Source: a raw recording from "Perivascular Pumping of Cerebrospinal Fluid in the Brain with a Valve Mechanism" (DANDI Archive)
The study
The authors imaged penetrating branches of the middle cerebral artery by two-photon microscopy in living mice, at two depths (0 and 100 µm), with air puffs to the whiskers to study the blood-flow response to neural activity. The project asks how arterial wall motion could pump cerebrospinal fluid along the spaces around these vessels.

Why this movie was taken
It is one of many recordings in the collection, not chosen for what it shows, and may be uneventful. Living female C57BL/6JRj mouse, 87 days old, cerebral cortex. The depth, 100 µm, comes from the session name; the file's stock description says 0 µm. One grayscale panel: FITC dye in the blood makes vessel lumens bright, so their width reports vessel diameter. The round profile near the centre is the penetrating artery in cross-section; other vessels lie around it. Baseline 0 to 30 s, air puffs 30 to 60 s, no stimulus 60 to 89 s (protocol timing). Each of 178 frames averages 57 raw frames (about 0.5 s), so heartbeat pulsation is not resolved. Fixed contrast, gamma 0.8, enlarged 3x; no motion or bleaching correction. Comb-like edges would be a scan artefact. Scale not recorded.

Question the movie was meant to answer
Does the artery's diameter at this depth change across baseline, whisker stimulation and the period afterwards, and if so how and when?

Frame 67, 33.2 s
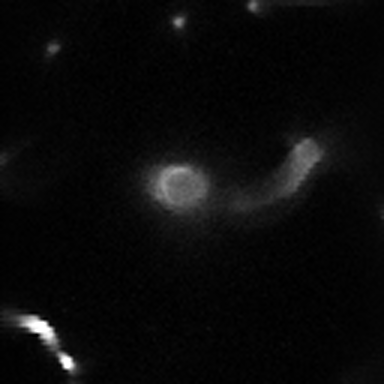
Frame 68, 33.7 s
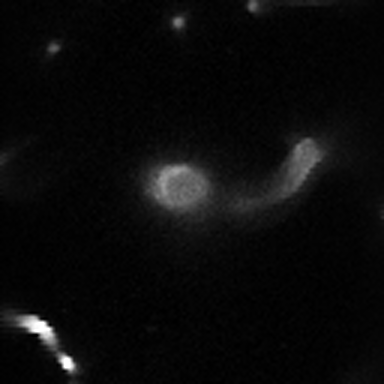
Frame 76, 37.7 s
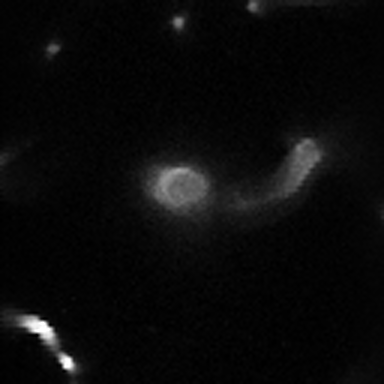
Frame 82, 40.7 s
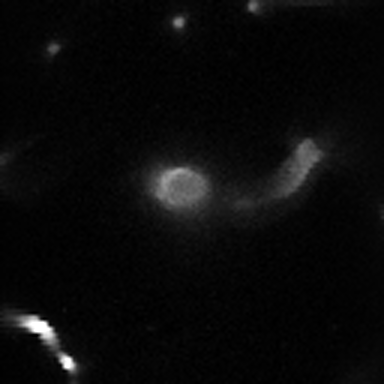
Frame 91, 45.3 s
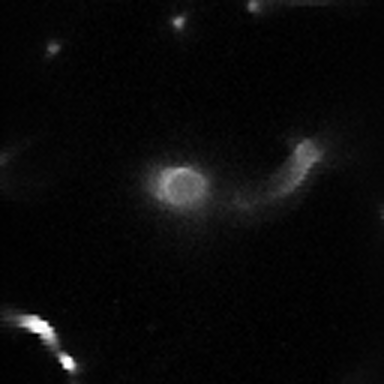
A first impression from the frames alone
The artery dilates twice and recovers fully in between, within one scheduled 30 s puff period, and the second dilation is the larger. Seen: mean lumen width rises about 10% from about 32 to 35 s, returns to pre-puff width by 42-45 s, then rises about 13% from about 48 to 51 s and is back by about 58 s. Both dilations rise in 2-3 s and fall over about 7 s, and variation is about 1% at other times apart from slow drifts. Established: sustained whisker stimulation often gives a peak followed by a plateau or a growing response, so full lapse and return is not the simplest expectation. Inference: a larger second response argues against simple fatigue of the smooth muscle or of neurovascular signalling. It suggests that the drive itself comes in two packets: grouped puffs, a late arousal or movement, or a stimulus-triggered slow oscillation with a period of about 16 s. According to the earlier summary, other recordings in the set widened in similar windows, which favours a cause locked to the protocol.

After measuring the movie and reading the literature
Brain artery widens twice during whisker puffs
During one nominal 30-second series of whisker puffs a mouse brain artery widened by about 9%, returned to its starting width and widened again by about 13%; 5 of 6 recordings from three mice show a clear second widening, at times that vary by about 10 seconds, although the first widening starts at almost the same moment in all six.

The tests that would decide the cause could not be run: there is no puff trigger record, no body, whisker or pupil record, no neural signal and no unstimulated recording. What follows separates what is seen from what is guessed.

Seen. In this movie the penetrating artery widens by 9.4% from 32.7 s, is back at its starting width by 43-48 s, and widens by 13.0% from 49.3 s. Thresholds agree, and the lumen is not saturated. A nearby vessel keeps its width throughout (r = -0.01 with the artery). One small capillary profile does dim and broaden at both events, so the field is not perfectly still. Half-second averaging and continuous raw frames cannot create such slow events.

Across six movies of three mice, the first dilation starts at 32.7-33.2 s in 6 of 6. A separate second one follows in 5 of 6, starting from 49.3 to 58.9 s; the sixth, rec_16006600, has only a 3% bump on an unrecovered shoulder. The same artery plane in this mouse gave 49.3 s once and 58.9 s another time. This goes against the first reader's idea of a cause locked to the protocol clock. The second rise is larger in 4 of 6 movies but not as a group (p = 0.69). The argument against simple fatigue therefore survives only as "not clearly diminished in 5 of 6".

Not settled. A fresh bout of arousal, movement or cortical activity is my leading guess (40%), but landmark jitter at the second dilation is raised in only 3 of 6 movies, one barely. Irregular puffs (22%) and a vascular recovery or rebound cycle (22%) remain open; for the latter, the first dilation's length does not predict the interval. Chance looks unlikely by rate (p = 0.0008 to 0.014, depending on how many spontaneous events are counted), but a per-movie comparison with baseline gives p = 0.24 and a 3% threshold gives p = 0.10; thresholds were chosen after looking.

The dataset record gives only protocol timing and the source paper could not be opened, so whether it shows this is unknown. The nearest paper read, PMC9780254, reports an early and a late phase of penetrating-arteriole dilation under 30 s puffs, with progressive growth. Left as different are the complete relapse and the variable second onset. Averaging does not reconcile them: the six-movie mean still returns to baseline at 44-48 s. I call it a new case of a known kind. Aligning trigger and behaviour records to these traces would decide it.

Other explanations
1. Irregular, paused or hand-delivered puffs (about 22%). For: the second rise is near or above the first's size in the same artery (ratio 0.90-1.38 in 5 of 6). Against: first onset is very regular; otherwise untestable without triggers.
2. Vascular rebound, vasomotion or recovery from a refractory state (about 22%). For: comes after relaxation in 5 of 6; intervals 13.6-25.7 s. Against: the length of the first dilation does not predict the interval (rho 0.26, p = 0.62, all six; 0.70, p = 0.19, five); after 60 s no further event of 2.5% or more in 4 of 6 movies (rec_16006571 has 5.0% at 80.1 s, rec_16006600 3.1% at 70.9 s), and the late-second movies leave only about 30 s to see one.
3. Late astrocyte-dependent phase of sustained hyperemia (about 8%). For: published in penetrating arterioles with 30 s puffs. Against: complete relapse. Averaging does not rescue this: the mean of these six movies still falls to about 0% at 44-48 s and its late part reaches only about 7% against 12% early.
4. Fixed two-bout protocol (about 5%). For: three movies start at 49.3-50.4 s. Against: 46.8, 54.9 and 58.9 s.
5. Chance (about 3%). Events of 7% or more outside the puffs: 2 in 342 s, 0.70 expected in 40-60 s over six movies, 5 seen (p = 0.0008); 0.0045 with 3 such events and 0.014 with 4. Against significance: thresholds were chosen after seeing the data; at 3% p = 0.10; per movie, 5 of 6 against 2 of 6 at baseline gives p = 0.24, against 0 of 6 afterwards p = 0.015. Second onsets do not differ from uniform over 40-60 s (p = 0.40).
6. Focus or motion artefact (under 1% for the artery), see observation checks.

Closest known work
Nearest opened: PMC9780254 (passages), Institoris et al. 2022, awake mice, penetrating arterioles of barrel cortex, 30 s air puffs. Same: early peak within 5 s, then a distinct late component, and two separate smooth-muscle Ca2+ drops at about 2.5 s and 20-30 s; mice ran more at puff onset and offset. Different: the reported diameter rises progressively in the late phase. Left as new: complete relapse between two dilations (5 of 6 movies) and the variable time of the second.
PMC3235153 (opened, passages): cat thalamus; maintained sensory stimulation can evoke about 30 s of vasomotion; oscillations near 0.14 Hz. Different: species, anaesthesia, oxyhaemoglobin signal, period about 7 s.
PMC7441569 (opened, passages): arterioles in awake mice dilate with spontaneous running and displace tissue. Different: no puffs.
PMC10923894 (opened, passages): 5 s puffs; its 'bimodal' means two groups of trials.
PMC12096159 (opened, passages): spontaneous vasomotion, background only.
PMC11023696 (abstract only): vasomotion entrained at 0.25 Hz by visual stimuli.
PMC3100929 (Drew et al. 2011): tried, not in the collection; PMC9780254 says earlier pial work in awake animals showed a bimodal response, so it may be closer than I could check.

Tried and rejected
Threshold dependence, saturation and lumen intensity as artefacts: do not explain it. Focus: bottom-left vessel width unchanged, though the top dot dims and broadens slightly at both events. Averaging and excerpting: each frame averages 57 raw frames (about 0.5 s), which blurs onsets by under a second and cannot make or remove 10 s events; raw frames 1-10146 of 10200 are used without gaps, so no excerpt hides the interval; gamma was inverted before measuring. Fixed second-bout time: not supported by a 46.8-58.9 s spread. 'Second larger' as a rule: 4 of 6, p = 0.69. My first draft's idea that trial averaging would smear the second event into a plateau: tested and wrong for these six movies, the mean keeps the gap at 44-48 s. Movement: mixed, 3 of 6. Puff-offset response: the 58.9 s onset precedes the nominal end by about 1 s, so this one could be an offset effect if the true stimulus ended early; the other five are too early. Searches ran out before a targeted search for repeated arteriole dilations gave results, so absence from print is not established.

